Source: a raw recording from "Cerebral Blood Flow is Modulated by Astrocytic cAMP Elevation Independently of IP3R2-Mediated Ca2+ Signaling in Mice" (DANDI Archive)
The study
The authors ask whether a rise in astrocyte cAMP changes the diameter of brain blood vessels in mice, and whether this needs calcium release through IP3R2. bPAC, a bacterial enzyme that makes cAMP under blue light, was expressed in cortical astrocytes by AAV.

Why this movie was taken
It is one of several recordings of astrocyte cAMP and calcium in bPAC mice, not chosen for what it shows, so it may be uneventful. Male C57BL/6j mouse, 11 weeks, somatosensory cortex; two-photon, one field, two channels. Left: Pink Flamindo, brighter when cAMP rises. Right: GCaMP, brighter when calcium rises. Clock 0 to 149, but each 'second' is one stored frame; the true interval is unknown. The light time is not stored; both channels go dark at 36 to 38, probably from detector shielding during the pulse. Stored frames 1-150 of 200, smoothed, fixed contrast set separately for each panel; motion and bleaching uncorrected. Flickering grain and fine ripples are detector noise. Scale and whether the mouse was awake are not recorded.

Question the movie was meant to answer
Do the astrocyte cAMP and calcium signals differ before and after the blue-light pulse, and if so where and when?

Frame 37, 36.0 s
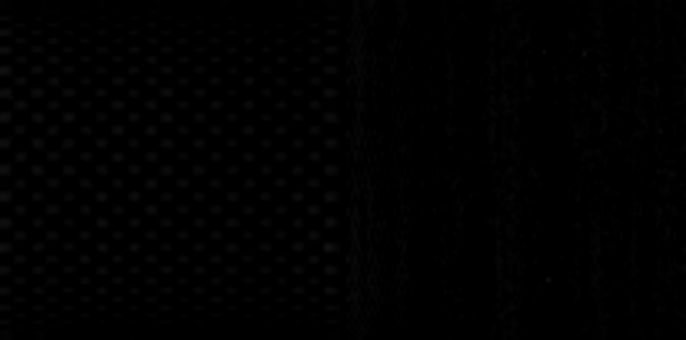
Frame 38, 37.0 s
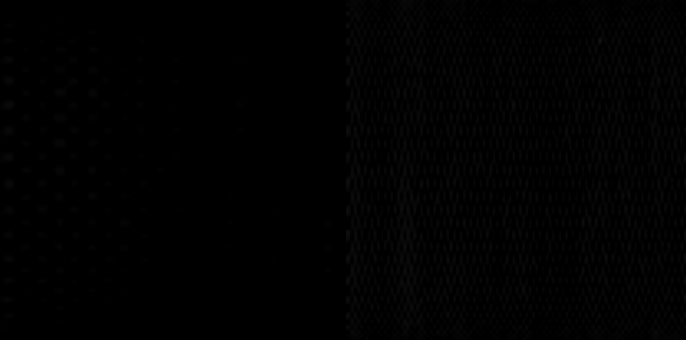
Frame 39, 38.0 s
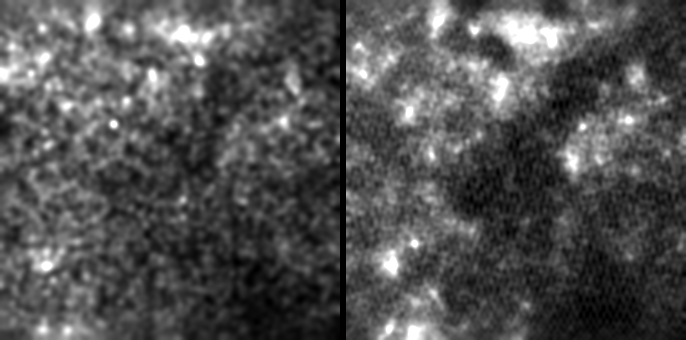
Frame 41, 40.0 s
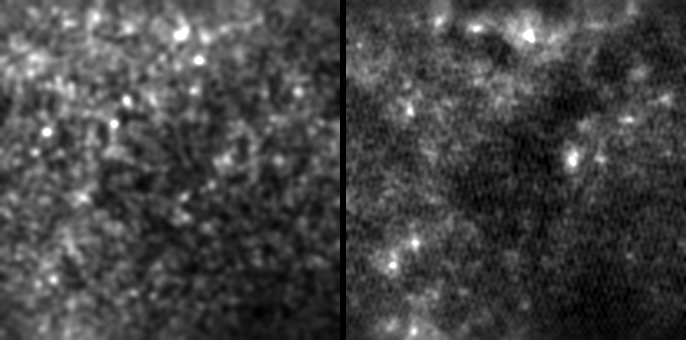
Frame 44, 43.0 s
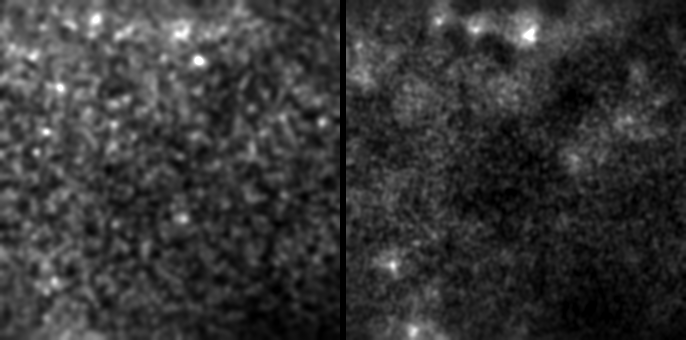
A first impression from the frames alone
Astrocyte calcium is already near its peak when detection returns and is mostly cleared within about five stored frames. Frames: when detection returns (clock 38), GCaMP averages about 2.3 times baseline above the display floor, is similar at clock 39, then drops sharply by 40 and is near baseline by 43. The gain is patterned and strongest at discrete sites, which an even offset or stray light would not produce. Established knowledge: cAMP can make IP3 receptors more responsive but is a poor direct trigger, so a surge this synchronous probably also needs IP3 or another trigger. Inference: bPAC-made cAMP acting with ongoing IP3 production, noradrenaline from a startle, or direct light action on the tissue could each explain it. The onset is hidden by the dark interval, and the movie cannot choose between them.

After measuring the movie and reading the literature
Astrocyte calcium jumps briefly after the light pulse
In all five recordings of this kind, star-shaped brain support cells called astrocytes show a short calcium surge soon after the presumed light pulse; in three of the five the image also shifts at about that time, so a startle is as good a suspect as the light-made messenger.

What could not be tested comes first: no calcium recording without bPAC, no behaviour record, no frame interval and no readable source paper were available. The cause of the surge is therefore open.

The surge itself is real. When detection returns at clock 38, astrocyte GCaMP is 2.30 times baseline, 2.21 at 39 and 1.02 by 43; 100 of 100 tiles take part. It recurs in 5 of 5 two-photon bPAC recordings, from three fields, and nothing outside the pulse window exceeds 1.22. Smoothing and fixed display contrast could not produce it. 'Near its peak at once' is not general: in rec_16130341 calcium is at baseline when imaging resumes and peaks six frames later, which also rules out a detector after-effect.

That late onset shows something the dark frames otherwise hide. Two frames before its calcium peak, the cAMP-channel image loses structure, as when tissue shifts in depth (0.95 to 0.82 after removing bleed-through). In rec_16130342, the same field, displacement is greatest in the first lit frame, and calcium peaks two frames later. rec_16130345 jumps over 2 px in both channels. So displacement accompanies the surge in 3 of 5 recordings and leads it in two, both of one field. Outside the pulse, 3 of 5 displacements in that field are followed by calcium rises, and 3 of 4 calcium events follow a displacement.

This fits a startle or arousal response, known to raise astrocyte calcium strongly without significant cAMP change (PMC6981284); LED light on the cortex of awake control mice also gave responses that authors ascribed to startle (PMC10487464). That the displacement is body movement and the messenger noradrenaline is inference.

Much goes against it. Main and rec_16130349 show no convincing displacement, though their structure signal is too noisy to judge. Two displacements had no calcium rise. Movement-linked rises reach 1.05-1.22, far below the post-pulse 1.78-2.40, and late maps match the pulse map weakly (r 0.35-0.37). In 341 the displacement itself comes late for a startle. GCaMP in main was already creeping up before the dark.

Light-made cAMP remains a serious rival. After bleed-through correction a lasting Pink Flamindo step is clear in 1 of 5, where focus had changed, but the sensor is too noisy to exclude smaller rises. Direct light action is also open, though naive anaesthetised mice showed no such response.

Verdict: observation confirmed, cause undecided; startle or arousal about 48%, cAMP about 30%, direct light about 15%. The next step is the same pulse in bPAC-negative GCaMP mice, awake and anaesthetised, with movement recorded.

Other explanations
1) bPAC-made cAMP drives or sensitises calcium release, about 30%. For: 5 of 5 recordings carry bPAC; post-pulse surges far exceed the movement-linked ones; in 342 Pink Flamindo stays about 7-10% up after bleed-through correction. Against: that lasting step is clear in 1 of 5 only, and focus changed there; main 2.9% before, 5.6% after (SD 2.6%), 349 0.4%, 341 -0.4%, 345 -5.9%. The sensor is too noisy in three movies to exclude a modest rise, and subtracting bleed-through may remove real cAMP signal.
2) Direct action of blue light on tissue, about 15%. For: 5 of 5 follow the presumed pulse; Optoalpha1AR-negative astrocytes responded to 1 s, 1 mW (274 of 358 cells, PMC8019746). Against: those lay beside opsin-positive cells and were largely purinergic; naive anaesthetised mice showed no astrocyte rise (PMC5290324).
3) Optical, detector or focus after-effect, about 5%. Against: in 341 calcium is 1.00-1.09 for four lit frames before it surges; displacement at clock 86 in 342 does not raise GCaMP.
4) Coincidental spontaneous event, about 2%. 5 of 5 fall within eight frames of the dark and nothing outside exceeds 1.22; 341's delayed surge is the one that could be coincidence.

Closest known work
Nearest opened: PMC6981284 (Oe 2020). Same: GCaMP and Pink Flamindo in astrocytes of awake mice; startle gave a large calcium rise (162%) with no significant cAMP change (104%). Differs: air puff, no bPAC, auditory cortex. Left as new: only that a calcium surge follows a bPAC light pulse with variable latency and, in 3 of 5 recordings, image displacement; this may be in the unread source paper.
PMC10487464 (opened): LED on the cortex of awake mice dilated arterioles in controls too, ascribed by the authors to seeing the light and startle. Differs: vessels, not calcium, in that test.
PMC8019746 (opened): blue light raised calcium in opsin-positive astrocytes after about 5.7 s, and at higher power in negative ones. Differs: Gq opsin.
PMC5290324 (opened): light alone dilates vessels without astrocyte calcium rise, anaesthetised.
PMC7947346 (opened): review; startle and enforced locomotion evoke alpha1-adrenergic astrocyte calcium.
PMC13355343 (opened): calcium/cAMP crosstalk in olfactory bulb astrocytes; prior work cited there has noradrenaline calcium via alpha, not beta, receptors.
PMC12554215 (opened): photoactivated cyclase in cortical astrocytes; the passages searched returned only references, no calcium result.
PMC2408587 (search summary only): cAMP augments IP3-induced calcium release in blowfly gland; supports rival 1 in principle.
PMC5544736 (search summary only): Pink Flamindo with a photoactivated cyclase.

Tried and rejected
Detector after-effect: rejected on 341's late onset. Clipping: at most about 2% of pixels, lowers peaks only. Bleaching/drift in main: late values 0.97-1.00. Processing: the supplied frames are resized, smoothed 2-3 px and shown with fixed contrast, which cannot make a 2.3-fold change in time; smoothing blurs sites, and if stored frames were averaged or excerpted, onset order within a frame is lost. Only the first 150 stored frames were seen. Bleed-through as cause of the structure loss: tested by subtraction and rejected, values barely change. Structure test: works in 341 and 342 (baseline correlation 0.95-0.96), uninformative in main, 345, 349 (0.52-0.63), where lack of a drop means nothing; main has two apparent structure losses (81-83, 109) without calcium rise, at frames with ripple noise. Calcium events in 345 at 50-51 (1.17) and 103 (1.12) show no structure loss, in that uninformative channel. Control vessel movie: vessel area dips briefly near the pulse (0.962, likely light leak), then 1-3% up; shifts had already been corrected, so it tests neither movement nor calcium. A startle paper on IP3R2 knockouts was not in the open collection. My first draft gave startle 60% and called movement general; the counts do not support that.

